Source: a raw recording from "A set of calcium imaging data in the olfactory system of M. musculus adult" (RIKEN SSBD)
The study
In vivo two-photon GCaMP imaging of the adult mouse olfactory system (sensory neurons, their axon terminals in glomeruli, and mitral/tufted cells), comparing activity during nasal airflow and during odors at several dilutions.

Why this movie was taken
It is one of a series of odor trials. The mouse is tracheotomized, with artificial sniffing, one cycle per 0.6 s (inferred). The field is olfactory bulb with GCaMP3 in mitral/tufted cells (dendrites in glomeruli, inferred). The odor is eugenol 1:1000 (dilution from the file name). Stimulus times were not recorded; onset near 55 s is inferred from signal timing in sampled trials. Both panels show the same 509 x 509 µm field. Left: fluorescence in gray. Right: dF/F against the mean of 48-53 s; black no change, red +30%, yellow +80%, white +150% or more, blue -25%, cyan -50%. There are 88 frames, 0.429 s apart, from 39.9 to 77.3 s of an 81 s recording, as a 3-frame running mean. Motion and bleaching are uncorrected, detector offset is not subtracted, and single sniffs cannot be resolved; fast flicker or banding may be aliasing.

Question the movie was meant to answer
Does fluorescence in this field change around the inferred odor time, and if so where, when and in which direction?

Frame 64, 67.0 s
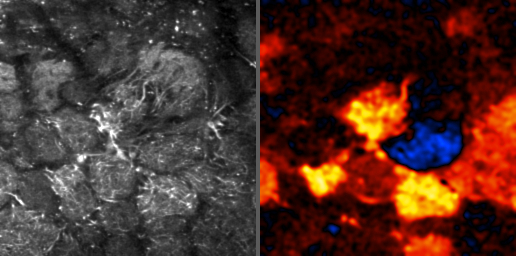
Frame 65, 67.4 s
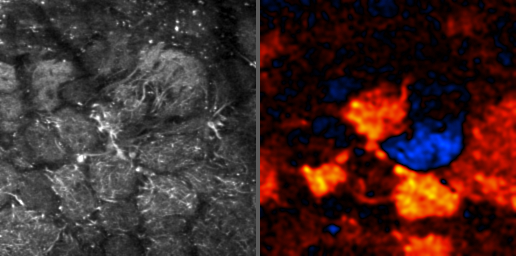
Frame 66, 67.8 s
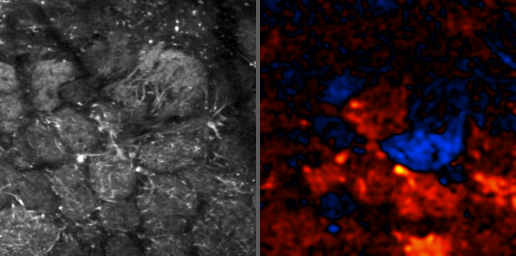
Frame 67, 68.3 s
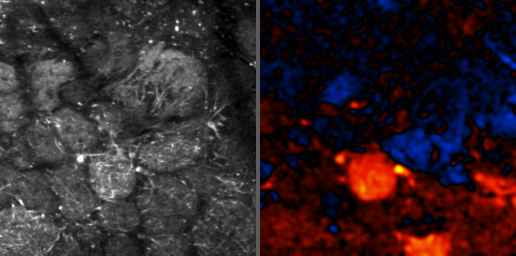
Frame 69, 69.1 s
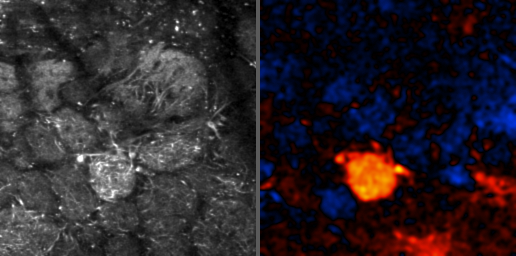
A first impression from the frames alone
One glomerulus is excited at eugenol onset, loses most of that during the odor, then stays in a strong excited state for nine seconds after the odor. Seen: calcium peaks near 95% early, falls to about 20%, drops below 10% at 67.4 s as other channels collapse, then climbs to 60-75% and holds to the end. The drop before the climb makes the late rise a separate event, not slow clearance. Pre-odor airflow swings here were only a few percent around a stable mean. Frame averaging shrinks ripples but not a sustained mean, so regaining the pre-odor airflow input is not enough; a gain change or new drive is needed. Inference: rebound or latched firing of tufted cells released from inhibition. An alternative the notes did not consider is a very sensitive receptor channel with non-monotonic concentration tuning. Low eugenol would excite it while concentration rises and again while residual odor washes out, and high eugenol would hold it down by lateral inhibition or sensory-neuron depolarization block.

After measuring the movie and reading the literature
One glomerulus switches on again after eugenol ends
In a mouse smelling eugenol, one spot of the olfactory bulb brightens when the smell arrives, fades while the smell is still there, then brightens again about a second after it stops and stays bright for at least nine seconds, in all three trials examined.

One glomerulus in this eugenol field responds twice, in three of three trials. It is excited at onset with its neighbours, loses most of that during the odor, and becomes strongly excited again about 0.7-0.9 s after an adjacent glomerulus falls. In the main movie dF/F reaches +96%, settles near +17%, touches +7% at 67.4 s, then averages +65% after 70 s until the clip ends. Eugenol_4 and Eugenol_5 give late means of +75% and +64%. In Eugenol_5 odor onset, offset and the late rise all come slightly later.

What decides the cause could not be tested: there are no blank trials, other dilutions, odor sensor, sensory-terminal images or later frames. The three trials come from one field, so this is repeatability in one glomerulus and not a rule.

It is not an imaging artefact on the tests available. Drift is small and no frames repeat. The running mean cannot create a nine-second rise, and surround subtraction leaves the rise and a small dip in every trial. Focus was not tested. The strong event is confined to this glomerulus and its neurites, but a cut-off glomerulus at the left edge shows a weak late elevation of 17-22%, and a small top-right patch stays 10-22% up.

The first reader's demand for new drive or changed gain stands. The proposed mechanism does not go further than possible. Purely latched, tonic firing fits less well, because ripple at the aliased sniff frequency is two to three times larger late. Its size relative to fluorescence and its phase relative to a suppressed neighbour hardly change, so residual odor and an airflow response of raised gain are both allowed. The ripple is damped fivefold and its control noise also rises late. General rebound is unlikely, since the suppressed neighbour overshoots only 7-11%.

Residual eugenol acting on a sensitive glomerulus that full dose holds down, and a circuit-made offset state, are about equally likely. Sensitive glomeruli that fall at high dose are common, and this one rises marginally early, but the offset dip counts against simple washout.

Long post-odor activity in mouse mitral/tufted glomeruli, with eugenol among the odors, is already published (PMC13066794), as largely separate or inverted onset and offset ensembles. What is left is the two-phase course of one glomerulus under artificial sniffing. The source paper could not be read, so its Fig. S4 may show this.

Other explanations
1. Circuit-made offset state: disinhibition, gain increase, or persistent external tufted cell excitation. About 42%, not separable from the preferred reading.
For: dip then rise; the late rise falls in the same second or so as recovery of the suppressed neighbour; ripple relative to F is 2.4-3.4% before and 3.6-3.8% late, and its phase relative to the suppressed neighbour is 35/32, 26/26, 29/30 degrees before/after, as if the airflow response were scaled up.
Against: the suppressed neighbour, with the larger airflow ripple, overshoots only 7-11%, so release from inhibition shared by both is not enough. Purely tonic latched firing does not predict the ripple growth. The ripple evidence is weak: it is aliased, damped to 0.19 by averaging, and the late control amplitude at nearby frequencies also rises (0.002 to 0.005-0.009).
2. Offset generated in sensory neurons (recovery from block or receptor-level inhibition). About 10%; no terminal imaging of this field.
3. Unrecorded event at valve closing (flow change, line contamination). About 5%; it must act strongly on one glomerulus, though the weak left-edge rise and a lower-right offset transient of about +15% show other offset changes. No blank trial excludes it.
4. Imaging or display artefact. About 1%. A running mean can smear but not create a rise lasting 9 s or a fall-then-rise; the two panels agree, drift is small, and neighbours do not share it. A z-shift confined to one glomerulus in 3 trials is unlikely but untested.

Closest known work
PMC13066794, nearest (opened in part): awake head-fixed Thy1-GCaMP6f mice, mitral/tufted glomeruli, odor sets include eugenol; odor-specific post-offset activity lasts seconds or longer. Same: long post-odor activity in mitral/tufted glomeruli. Differs: ON and OFF ensembles there are nearly mutually exclusive and anticorrelated; here one glomerulus is excited at onset, falls, and is excited again, in a tracheotomized mouse with (inferred) artificial sniffing, so sniff changes are a less likely cause. What is left as new is only this two-phase time course with a sustained second phase, in one glomerulus.
PMC11908152 (passages): glomeruli that rise then fall with concentration; no post-odor rise in the passages read.
PMC3578271 (passages): juxtaglomerular neurons with transient OFF responses, and rebound after inhibition in 4/7 cells; differs in cell type and duration.
PMC8059884 (passages): onset-transient and prolonged glutamate responses; no late re-excitation in the passages read.
PMC3610170 (passages): awake offset responses can come from sniff bursts.
PMC8127944, PMC5719977: passages searched, nothing matching. Patterson et al. 2013 (odor afterimage) and Pirhayati et al. 2024 (title in a check's reference list) not opened.

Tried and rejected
- Slow calcium clearance: rejected; signal falls before rising in 3 of 3 trials and most excited neighbours clear within about 1.5 s.
- Neighbour glow as the whole cause of dip or rise: rejected by surround subtraction, but the surround accounts for part of the plateau and dip (0.06-0.10 of F0 in the plateau).
- Drift, repeated frames, saturation: rejected.
- Rebound shared with the suppressed neighbour: it overshoots only 7-11%.
- My earlier claim that the late rise is confined to one glomerulus: narrowed after the tile scan; other tissue ends below baseline (down to about -0.2), so 'neighbours return to zero' is approximate.
- Onset/late pattern correlation of 0.92-0.94: weak, because base brightness correlates at 0.85-0.86 with the late pattern.
- Two bright spots beside the glomerulus as parent cells: the left one rises slowly and stays at about +0.37; the tile holding the right one stays at +0.5 to +0.7 through offset. They do not share the dip, and my first right ROI was misplaced; no cell-type claim.
- Absolute ripple phase: sensitive to the assumed frequency, so dropped. Relative phase differs during odor (39-53 degrees), which fits no single reading.

